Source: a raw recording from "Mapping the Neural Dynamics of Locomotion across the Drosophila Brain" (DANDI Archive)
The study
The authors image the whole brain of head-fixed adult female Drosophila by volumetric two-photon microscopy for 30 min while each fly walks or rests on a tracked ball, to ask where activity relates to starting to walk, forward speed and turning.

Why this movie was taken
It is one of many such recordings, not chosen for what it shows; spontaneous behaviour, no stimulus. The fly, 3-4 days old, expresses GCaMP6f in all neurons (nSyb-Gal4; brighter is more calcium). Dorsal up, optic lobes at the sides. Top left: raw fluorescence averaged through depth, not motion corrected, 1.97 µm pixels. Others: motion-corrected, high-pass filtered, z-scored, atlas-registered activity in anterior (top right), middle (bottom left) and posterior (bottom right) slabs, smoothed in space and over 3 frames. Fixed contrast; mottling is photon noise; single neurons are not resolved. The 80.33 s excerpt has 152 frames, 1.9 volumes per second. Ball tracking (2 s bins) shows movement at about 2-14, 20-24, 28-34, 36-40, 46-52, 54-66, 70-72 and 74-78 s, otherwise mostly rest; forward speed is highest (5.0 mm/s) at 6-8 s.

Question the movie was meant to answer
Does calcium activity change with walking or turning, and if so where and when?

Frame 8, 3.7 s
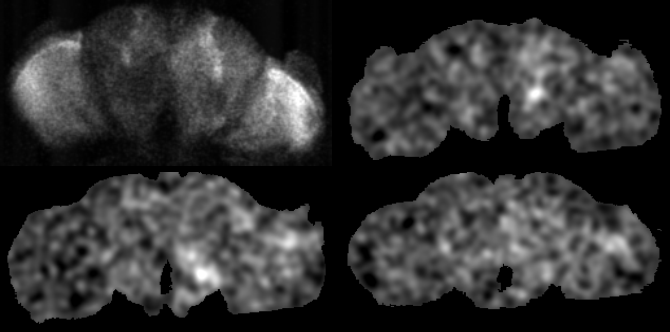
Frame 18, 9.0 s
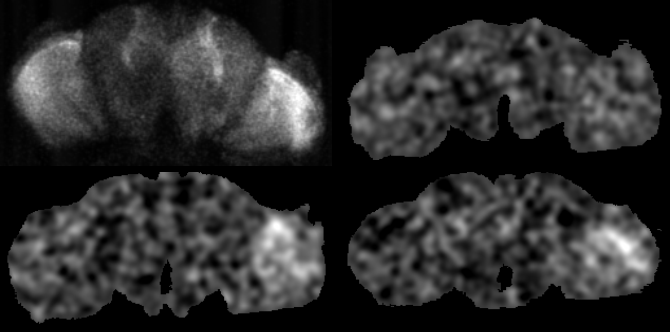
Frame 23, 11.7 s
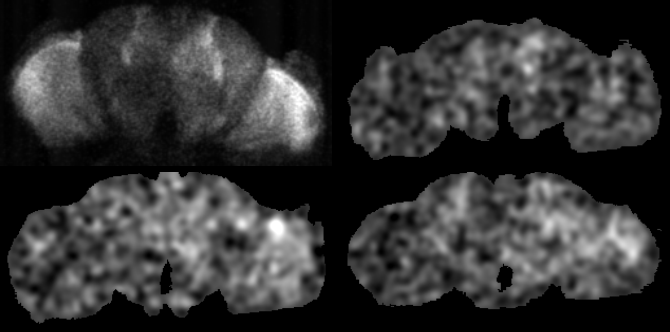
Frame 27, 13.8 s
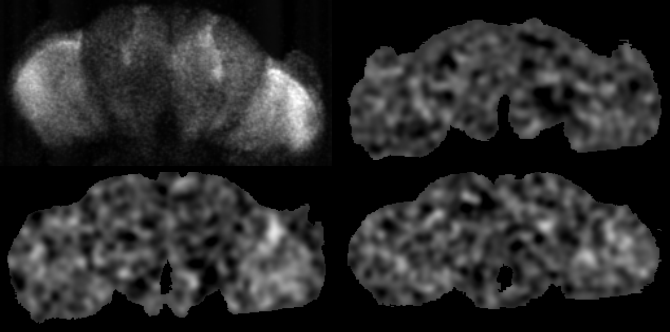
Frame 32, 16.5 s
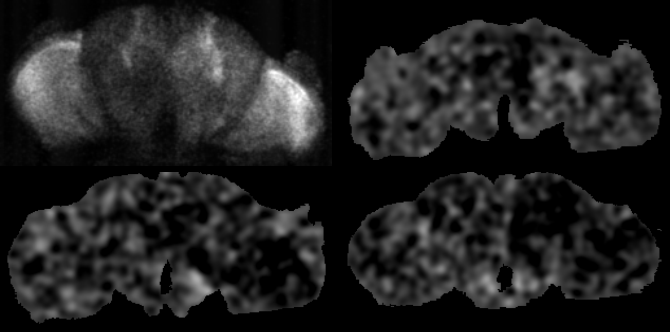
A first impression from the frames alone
A compact visual-system spot switches on three times at the same place in the otherwise quiet lobe, each time in rest or at the edge of a bout. Seen: a small bright spot appears at 1.6-2.1, 18.1-18.6 and 68.6-69.2 s at nearly the same atlas position, lasts about 1 s, and is among the brightest posterior features while the other lobe is low. It is not visible at the walking peaks shown. At 18.1 s a fainter patch lies in the middle slab of the same lobe, so the source probably extends in depth. Each event falls about 2 s or less before movement is tracked, or just as it starts. Known: smoothed photon noise produces blobs, but rarely this bright or repeatedly in one place. Inference: a small group of visual neurons, or one large-field cell's arbor, fires spontaneously, responds to a small visual event such as a leg or antenna crossing the view, or belongs to a pre-movement event. Three events cannot establish a link to walking, and a raw brain shift of 1-2 µm accompanies the third.

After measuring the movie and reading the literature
One visual-brain spot flashes around rest's end
In one of six flies, the same small spot in one visual lobe lit up four times in 80 seconds for about a second each, every time starting in rest shortly before tracked movement and in the same image volume as a small brain shift; the cause is untested.

In 1 fly of 6, one small site in the posterior part of the display-left optic lobe lit up four times in 80 s. What caused it is untested: the excerpt lacks depth-resolved planes, the tdTomato channel and video.

Seen. Three flashes at 1.6, 18.1 and 68.6 s reach about 7 robust sd within about 3 pixels of one place; the first reader missed a weaker fourth at 35.6 s (5.5 sd). Each lasts about a second. Averaged over the events, the raw uncorrected panel has its brightest lobe point there too, with a 9-13% rise. Z-scoring, filtering and registration therefore did not create it. The raw panel shares the same photons, however, so it does not rule out motion, and depth averaging hides the plane. The middle-slab extension is not reproducible, and the site is mid-lobe rather than dorsomedial.

Repeated flashing at one place is not itself special: 10 of 36 lobe-slabs across the six flies hold a site with four or more strong episodes. Those checked fire mainly while the fly moves. This one starts at rest every time. No other fly (0 of 5) shows it here; fly_100 has two rest-time flashes near the mirror position, a weak echo.

Walking. All four begin in the last two-second bin of rest, but given rest that is p 0.05-0.08, and four of eight onsets have no flash. A pre-walk command is not supported.

Brain shift. All four onsets coincide with an upward step of the lobe, measured with the spot masked (ranks 3, 4, 7 and 1 of 152; against rest frames p<0.0001 at the exact frame, 0.0022 within one frame). The test was chosen after looking. Against a simple link, the first event is not brain-wide, and three of the seven largest lobe steps have no flash. Those silent steps, the flat local brightness and the absence of a dark partner also speak against sideways motion as the cause. An axial or very brief jerk remains possible.

Reading. A real local discharge is likely (about 0.8). That it accompanies a brief movement at rest is the leading version (about 0.45), as self-motion vision or motor-related input; this mechanism is inferred. Small retinal movements are known to drive visual neurons (PMC10103069). A stimulus-free or laser-evoked discharge is close behind (about 0.35): PMC6395010 already reports sudden medulla-column discharges. What remains new is one fixed, rest-time site in one fly. The source paper could not be opened; its abstract is silent.

Decisive: full 30 minutes, plane-resolved green and red channels, frame-rate tracking and video.

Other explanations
1) Motion artefact (about 0.17). For: steps at 4 of 4 onsets; raw panel is not an independent check. Against: similar up-steps at f82, f87 and f89 give no spot (raw -0.9 to 1.5 sd); mean gradient at the site 0% vertical, -1.7% per px horizontal, too small for a 10% rise from about 0.5 px; no dark partner near the spot (minimum -0.8 sd; but the display clips low values). Not excluded: axial shift, or a fast jerk in the few planes holding the spot.
2) Spontaneous or laser-light-evoked discharge unrelated to movement (about 0.35). For: PMC6395010 describes such discharges; jerk link is post hoc and imperfect; absent in sustained walking. Against: jerk coincidence at all onsets.
3) Photon noise (about 0.03). Against: four events of 5.5-7.7 sd at one place. The uniform-placement figure of 5e-7 overstates this, since noise and signal are not uniform and hot sites are common.
4) Pre-motor signal causing walking (about 0.03): absent at 4 of 8 onsets.

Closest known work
Nearest: PMC6395010 (opened, passages read): pan-neuronal whole-brain imaging; 'sudden discharges in medulla columns projecting to lobula layers', likely due to excitation light, possibly intrinsic. Same: abrupt local optic-lobe discharges without a stimulus. Left as new: one fixed site, four times, at rest, coinciding with brain shifts; n = 1 fly.
PMC10103069 (opened, passages read): spontaneous retinal saccades, often under 1 degree; retinal movements that small drive lobula-plate HS/VS cells, with a weak possible efference copy in darkness. Differs: patch clamp of identified cells.
PMC10495430 (opened, passages read): residual activity is sparse and local; slight rise before running but no dedicated transition cells. Differs: nuclear imaging of cells near the dorsal surface.
PMC10168698 (opened, passages read): some components, including OL-PLP-WED, rise before walk onset. Differs: large regional components.

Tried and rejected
Recurrence as proof of specialness: rejected, 10 of 36 lobe-slabs have comparable recurrence. Lateral motion of a bright edge: step ranks with spot masked, jerks without spot, gradient and dark-partner checks do not support it. Depth continuation: not reproducible. Standing pair with the focus at (68,79): r 0.47 overall, -0.02 without events. Pre-walk specificity: not significant given rest. Jerk-triggered posterior spots elsewhere (top four up-steps): local left-lobe excess in fly_099 (67,51; p 0.01, driven by f35 and f130, as f82 and f87 have no spot); fly_094 at other, medial sites in both lobes (p 0.000 of 300 draws and 0.003; several of these fall in walking); none in fly_097, 100, 101, 089, so 1 of 5 others, at another place. Neuropil layer could not be identified. Order of jerk and flash cannot be resolved: 0.53 s volumes, 3-frame smoothing.

